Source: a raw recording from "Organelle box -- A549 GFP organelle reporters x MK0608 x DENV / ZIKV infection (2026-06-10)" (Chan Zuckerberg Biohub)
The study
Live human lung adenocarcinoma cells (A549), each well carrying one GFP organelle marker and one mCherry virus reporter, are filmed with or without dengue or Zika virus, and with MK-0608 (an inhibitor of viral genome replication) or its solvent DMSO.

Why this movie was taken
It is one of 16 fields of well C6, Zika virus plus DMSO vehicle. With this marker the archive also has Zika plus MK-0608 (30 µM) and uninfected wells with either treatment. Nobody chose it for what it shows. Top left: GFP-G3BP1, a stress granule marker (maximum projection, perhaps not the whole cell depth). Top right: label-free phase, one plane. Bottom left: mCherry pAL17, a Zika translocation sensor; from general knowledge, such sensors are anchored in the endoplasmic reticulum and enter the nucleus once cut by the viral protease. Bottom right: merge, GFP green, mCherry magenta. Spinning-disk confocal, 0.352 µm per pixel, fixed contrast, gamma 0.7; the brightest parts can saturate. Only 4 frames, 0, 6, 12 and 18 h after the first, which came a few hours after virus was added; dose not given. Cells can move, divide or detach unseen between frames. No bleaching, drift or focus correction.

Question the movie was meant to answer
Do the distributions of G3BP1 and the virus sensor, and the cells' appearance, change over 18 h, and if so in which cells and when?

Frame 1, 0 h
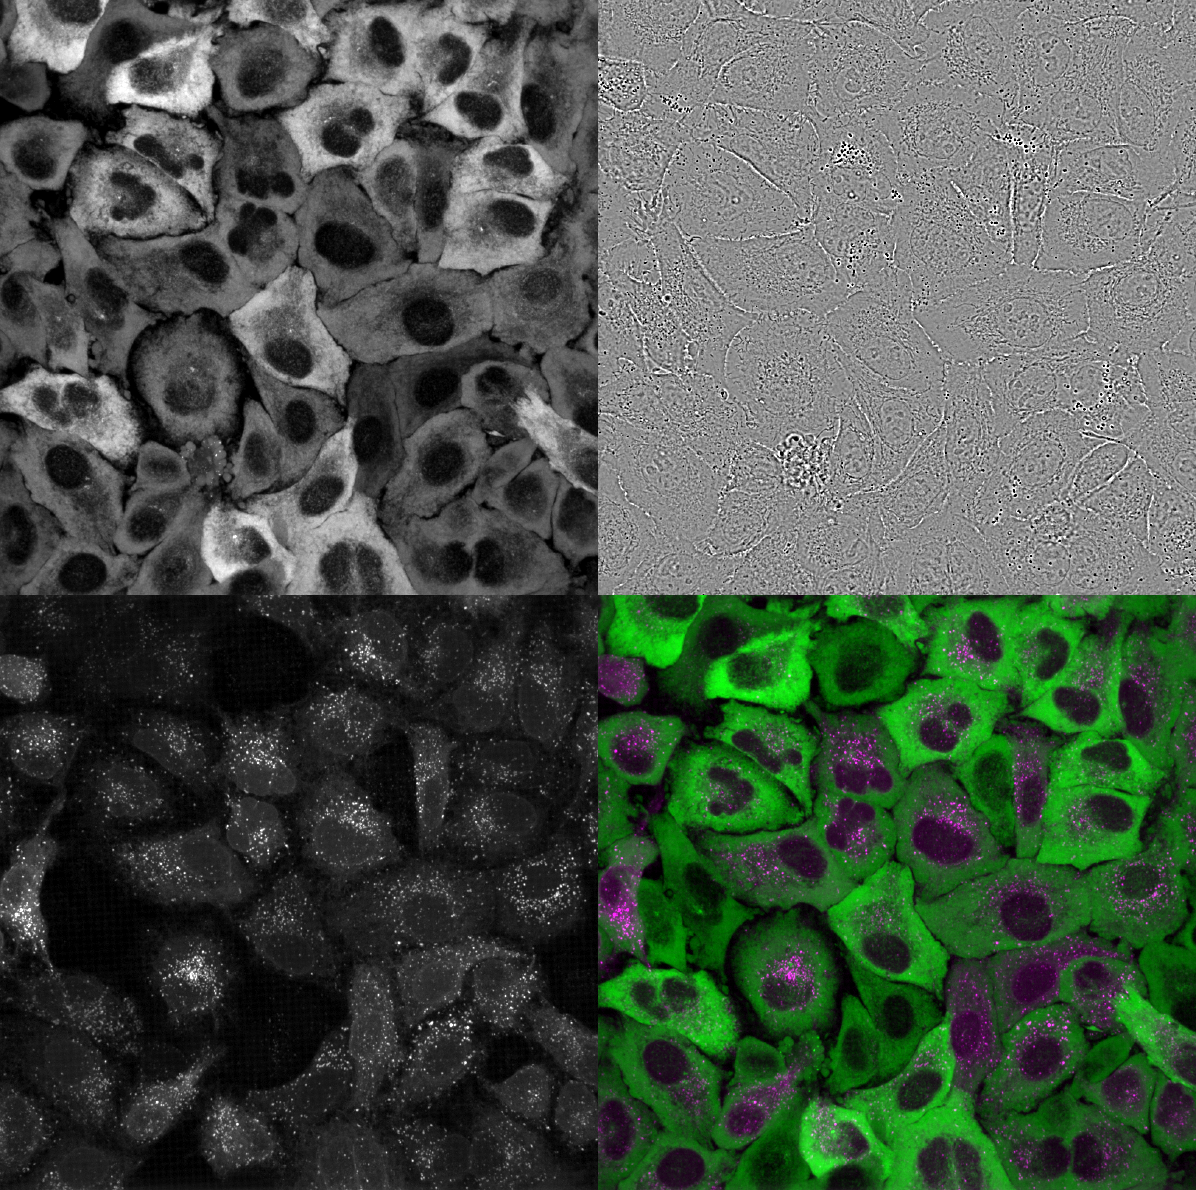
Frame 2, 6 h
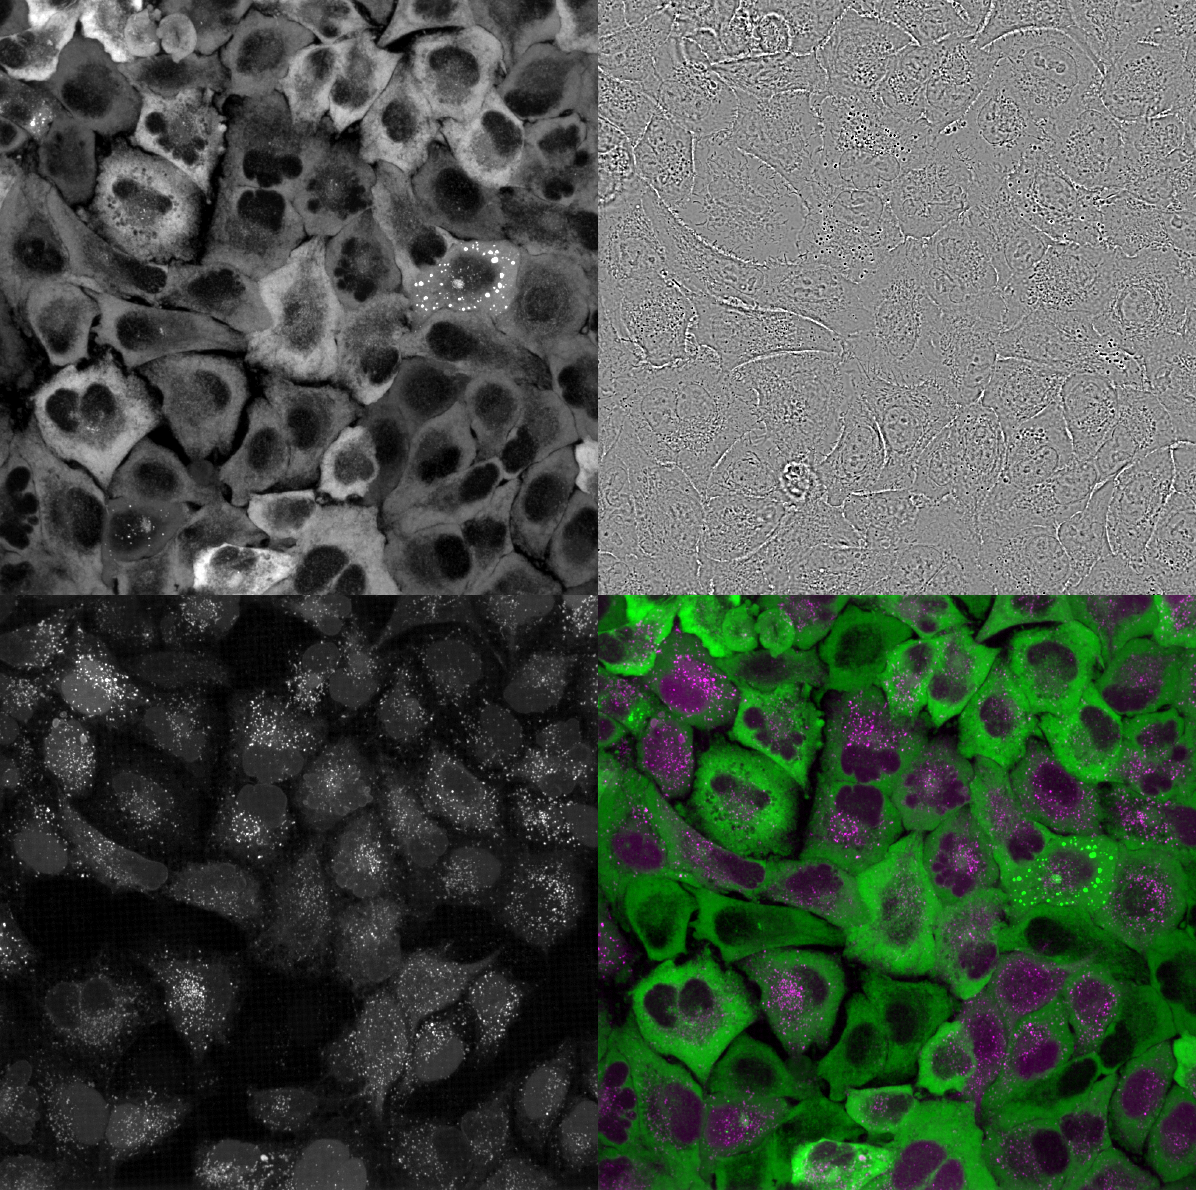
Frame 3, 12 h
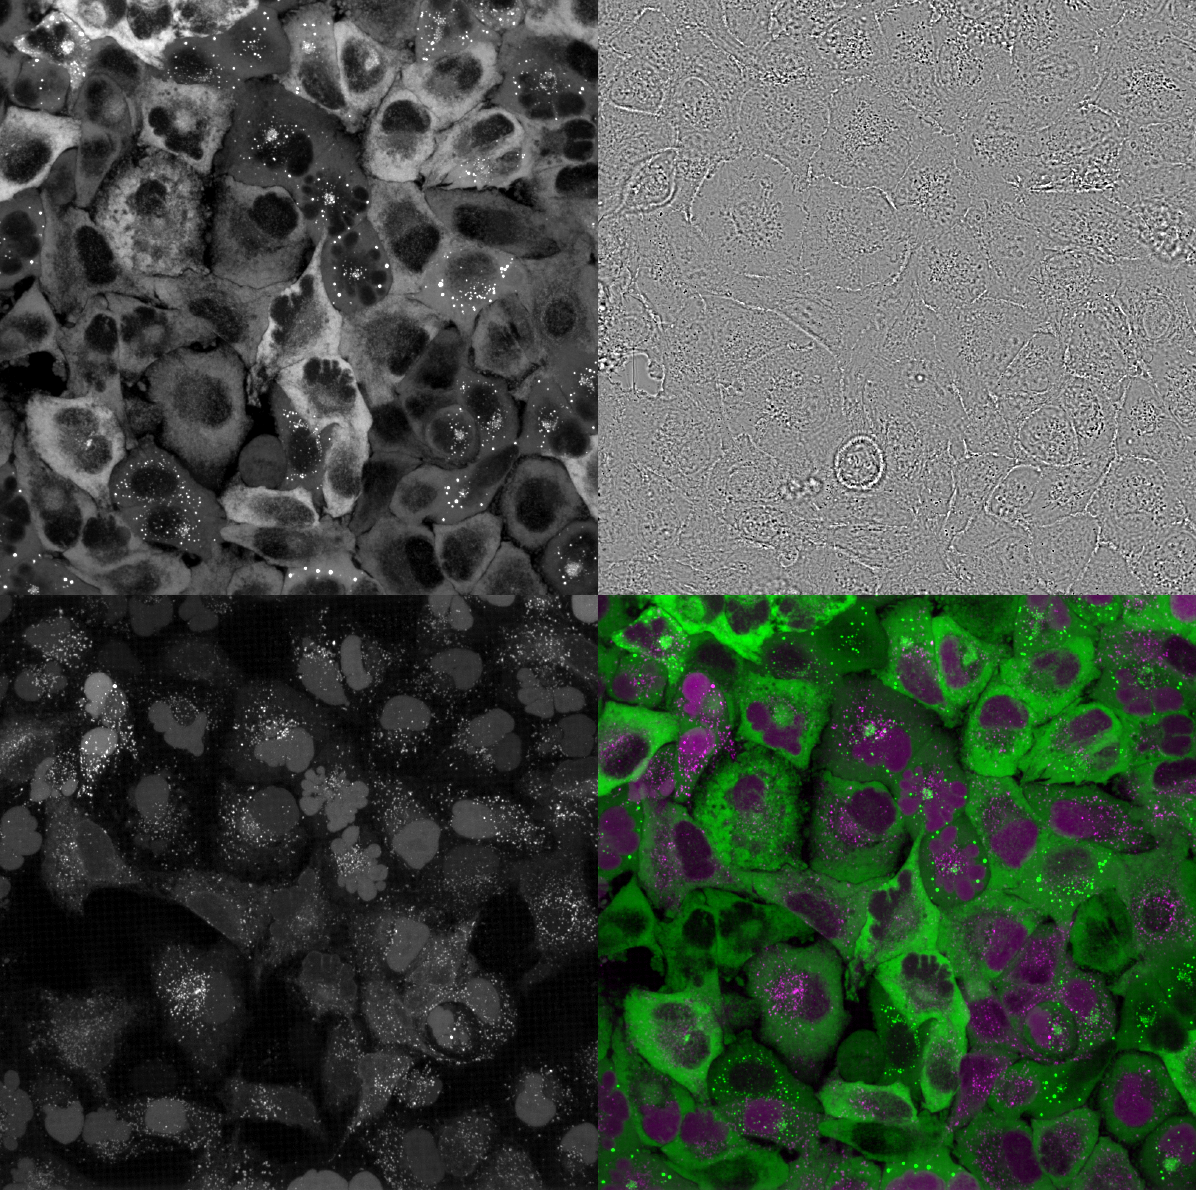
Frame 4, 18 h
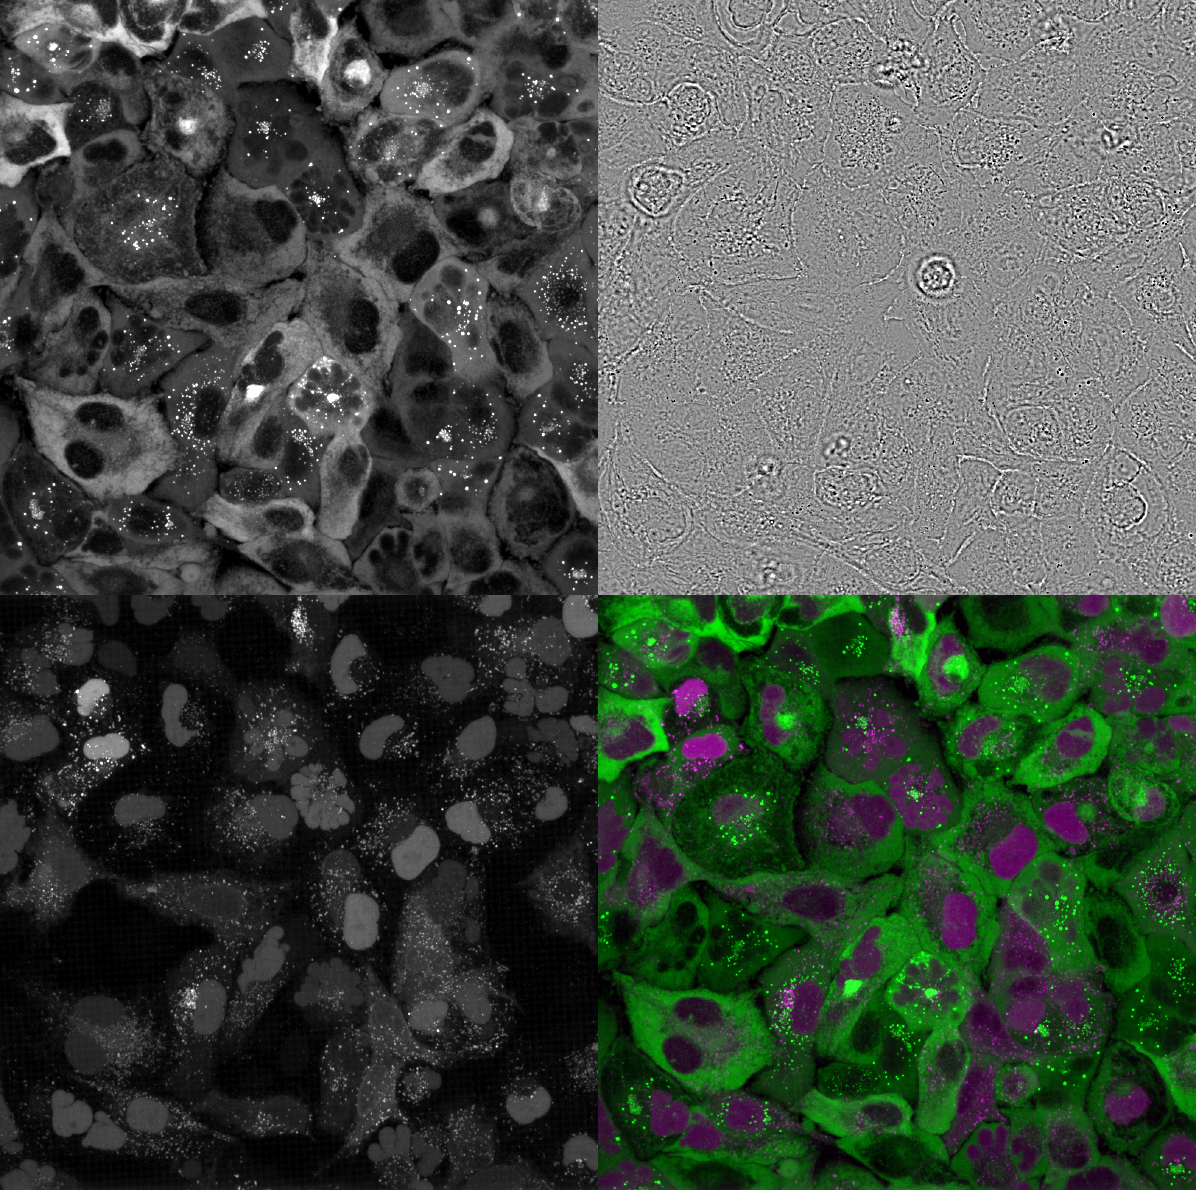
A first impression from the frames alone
Loss of diffuse G3BP1 may follow granule formation and mark its age. Frames: the first granule cell is not dim at 6 h, and the cell most likely to be it at 18 h is dimmer. The lobed pair is mid-grey and diffuse at 6 h, then dim with granules at 12 h. The vacuolated cell is bright through 12 h, then dim with granules at 18 h. The finger-lobed cell, which gained granules after 12 h, is still bright. This order argues against dimness being only a pre-existing trait of granule formers. Inference: sequestration should act as soon as granules form, so further fading suggests halted synthesis, degradation or cleavage of G3BP1, or cell flattening. Cell identities across 6 h gaps are probable, not certain, and only a few cells are involved.

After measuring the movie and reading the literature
G3BP1 dimness not shown to mark granule age
In one well of Zika-infected lung cells, the background glow of the stress-granule protein G3BP1 often drops around the time granules appear and sinks slowly later, but cells without granules fade at least as much, so dimness does not tell how old a cell's granules are.

What cannot be tested comes first: no 3D volume, no second marker, four frames 6 h apart and one infected well, so no cause of dimming can be shown, and granule age can be followed over 12 h in only four cells.

G3BP1 is normally spread through the cytoplasm and condenses into granules when translation is blocked. The first reader proposed that the diffuse pool keeps falling after granules form, so that dimness tells granule age. The named cells look roughly as described: the first granule cell falls from 0.317 to 0.242 between 6 and 18 h, the vacuolated cell is dim once granular, and the finger-lobed cell stays bright. The lobed pair, however, were dim before any granules.

A slow fall after granules is seen. All 4 tracked cells granular since 6 h are dimmer at 18 h (0.64-0.91), and 22 of 28 cells granular at 12 and 18 h fall, though only 9 by more than 10%. This counts for the reader. But granule-free cells in the same fields do the same or more: 5 of 6 fall from 6 to 18 h, and 16 of 21 from 12 to 18 h, 14 of them by more than 10%. Median 12-18 h ratios are 0.95 for granular and 0.78 for granule-free cells. Old- and new-granule cells do not differ at 18 h (p=0.55). I therefore find no support for dimness as a mark of granule age. I do not claim the converse, that granules protect the pool: that difference vanishes in two of four fields and holds in only 48% of runs with jittered regions.

Around granule appearance the change is large but variable: 10 of 16 cells fall by more than 10%, and 4 rise. The method thus detects large falls, to 0.48 of the start, when they occur. Infected fields lose 19-31% of granule-filtered signal over 18 h, uninfected 5%, MK-0608-treated 12%, so some dimming goes with infection in these wells.

Could the data treatment produce this? Partly. A maximum projection brightens rounded cells and dims spread ones, granules saturate, opening filters lower textured cytoplasm more than smooth granular cytoplasm, and hand-chosen regions were scored unblinded. P values treat cells as independent although they share one well.

The nearest work opened, PMC6613768, reports a modest fall in G3BP1 in Zika-infected Huh7 cells and no cleavage fragment. PMC7008361 describes small RNase L-dependent G3BP1 bodies in A549 cells, a plausible but untested identity. No paper comes with the movies. Nothing new is established.

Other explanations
1. Granule-linked progressive loss (halted synthesis, degradation, cleavage). For: 4 of 4 early cells and 22 of 28 later cells decline. Against: no steeper than granule-free cells; total GFP median 1.02; no old/new difference (p=0.55). About 12%. Infection-wide halted synthesis or degradation, not linked to granules, remains open.
2. Sequestration at formation. For: median diffuse 0.86 and total about 0.92 over 16 conversions (medians taken from a check ratios). Against: total falls to 0.53-0.68 in 3 cells. Contributes.
3. Flattening or thickness in the projection. For: the vacuolated cell spreads; early cells W6 and a6 lose diffuse but not total signal. No volume marker; cannot be excluded.
4. Bleaching or focus. Uninfected field loses 5%, infected 19-31%; bleaching alone is insufficient, but well-specific focus is untested.
5. Pre-existing dimness only. For: lobed pair, DK1, DK2. Against: C, Q5 and b2 were bright and dimmed; 12 h level does not separate future converters from others (p=0.93).
6. RNase L-dependent bodies with mRNA decay. For: known in A549, and granules look small and round. Untested.

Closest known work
PMC6613768 (opened by passages), the nearest: Zika in Huh7 cells, modest decrease in G3BP1 on Western blots, no cleavage product. Same virus and protein; bulk, other cell type, days 1-3, not aligned to granules. What is left as new: nothing established; only single-cell live data that fail to support an age rule.
PMC7008361 (opened by passages): in A549 and U-2 OS cells RNase L makes small G3BP1 bodies and shrinks preformed stress granules. Stimulus is poly(I:C); the passages read do not address diffuse G3BP1 with granule age.
PMC8177694 (opened by passages): RNase L and protein synthesis with dengue and influenza; not G3BP1 level.
PMC3832613, PMC4936126 (abstract openings only): G3BP1 cleavage in infections by other viruses.

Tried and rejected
Hand-placed 11-pixel patches landed on nuclei, edges and neighbours; replaced by ellipses. Automatic spot counts also counted texture and edges in uninfected cells; not used for granule number. Bleaching alone rejected with the uninfected field. My first reading, that granular cells stay level, was too strong and is narrowed after a check: many decline slowly, but not more than granule-free cells.

